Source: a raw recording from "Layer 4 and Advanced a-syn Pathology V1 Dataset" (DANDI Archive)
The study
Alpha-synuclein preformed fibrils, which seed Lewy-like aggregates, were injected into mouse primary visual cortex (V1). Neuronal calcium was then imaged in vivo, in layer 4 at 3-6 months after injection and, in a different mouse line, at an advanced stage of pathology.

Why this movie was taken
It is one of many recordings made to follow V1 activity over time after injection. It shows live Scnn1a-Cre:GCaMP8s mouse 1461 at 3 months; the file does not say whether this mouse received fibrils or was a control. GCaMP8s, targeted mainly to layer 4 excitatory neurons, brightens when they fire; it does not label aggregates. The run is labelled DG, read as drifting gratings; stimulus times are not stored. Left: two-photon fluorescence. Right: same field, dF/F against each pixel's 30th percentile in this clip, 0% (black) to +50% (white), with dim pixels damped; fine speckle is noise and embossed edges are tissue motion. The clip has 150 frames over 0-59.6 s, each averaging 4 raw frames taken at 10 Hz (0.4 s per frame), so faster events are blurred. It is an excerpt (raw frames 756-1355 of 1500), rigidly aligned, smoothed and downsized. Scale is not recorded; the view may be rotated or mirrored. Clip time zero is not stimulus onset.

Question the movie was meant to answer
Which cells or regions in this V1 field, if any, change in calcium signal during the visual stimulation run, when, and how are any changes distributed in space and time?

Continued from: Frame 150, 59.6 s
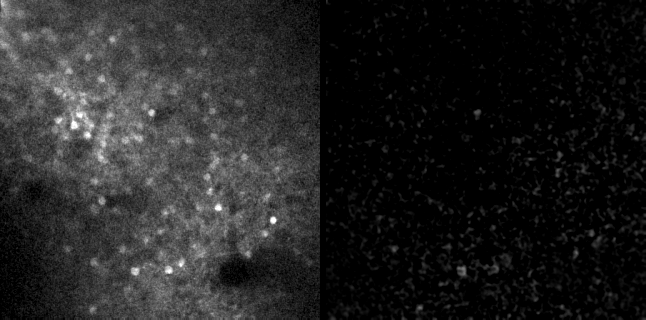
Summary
Layer 4 excitatory neurons receive visual thalamic input and pass it largely to layer 2/3. When one fires, calcium enters and GCaMP8s brightens, then fades as calcium is cleared. Here a sparse, changing set of neurons was active. One very bright soma near the vessel stayed high from about 2.4 to 6.0 s, probably through repeated spiking, before scattered cells took over. The far-side neuron fired near 1.6, 5.6, 9.4, 13.6, 17.4 and 21.4 s, fell silent from about 25 to 35 s, then fired near 37.5, 41.6, 45.6, 49.6, 53.2 and 57.6 s, a rhythm of about 4 s. Cells around the vessel grouped at 23-25 s, the vessel-facing cluster cell was prominent at 26.5-35.5 s, and the vessel group partly returned at 36-39, 44 and 56 s. The deepest field-wide lulls, about 10% below baseline, fell at 6.4-8.0, 50.0-52.0 and 54.8 s. Field-wide brightening also recurred about every 4 s, by up to 14%. Obvious blurring was confined mainly to 28-31 s, with small displacements in many other frames after 24 s, so movement explains single rims and spots better than it explains this rhythm.

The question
Largely answered for which cells and when, and partly for visual drive. Scattered somata across the labelled field change, in the dense cluster, the corner, the row and around the vessel, with transients lasting from under a second to several seconds. Clear examples are the far-side neuron at 13.6 s, the vessel group at 23.6 s, the vessel-facing cell at 32.0 s, and the neuron between the second outlying cell and the labelled corner at 26.0 and 38.8 s. Groups sometimes overlap, but no travelling wave is evident. The tissue signal repeats with a 4.0-s period. The same period appears in four other grating runs, two from this mouse and two from others, but not in the one spontaneous run compared. About one in six of the most active spots here carries a strong 4-s component, against one in fifty in that spontaneous run. The grating cycle is therefore the likely pacemaker of part of the activity, superimposed on slower, unpaced bouts. Stimulus times are not stored, so no response can be assigned to a grating, and without known treatment nothing can be said about synuclein.

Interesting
The far-side neuron and a dense-cluster soma share the 4-s rhythm and its phase at 37-46 s, while the vessel-facing and very bright cells fire in long bouts that ignore it. The far-side cell's silence at 25-35 s could mean non-preferred gratings or a change of state. Confidence in the rhythm is high, in the reason for the gap low. Stimulus timestamps and orientation tuning would test this.

The vessel-edge cell and its thin process brighten repeatedly with row somata (36.4, 44.4, 56.0 s), but the row members differ: mainly the vessel-end soma at 36.4 s, the middle one at 44.4 s, and the middle one with a neighbour at 56.0 s. They may share input. Confidence is low to moderate, because focus shifts could reveal cells together. Volumetric imaging with a calcium-independent reference label would help.

The deep lulls dim somata and surroundings almost in proportion. They could reflect a fall in neuropil activity with arousal, or a drop in illumination or collected light. GCaMP8 indicators do give strong neuropil signals [PMC10060165]. Pupil and running records, a laser power trace and a calcium-insensitive fluorophore would separate these.

Very bright somata near the vessel keep high raw fluorescence when dF/F is low. They could express more indicator or hold raised resting calcium. Fluorescence-lifetime calcium imaging and later staining for phosphorylated synuclein would help.

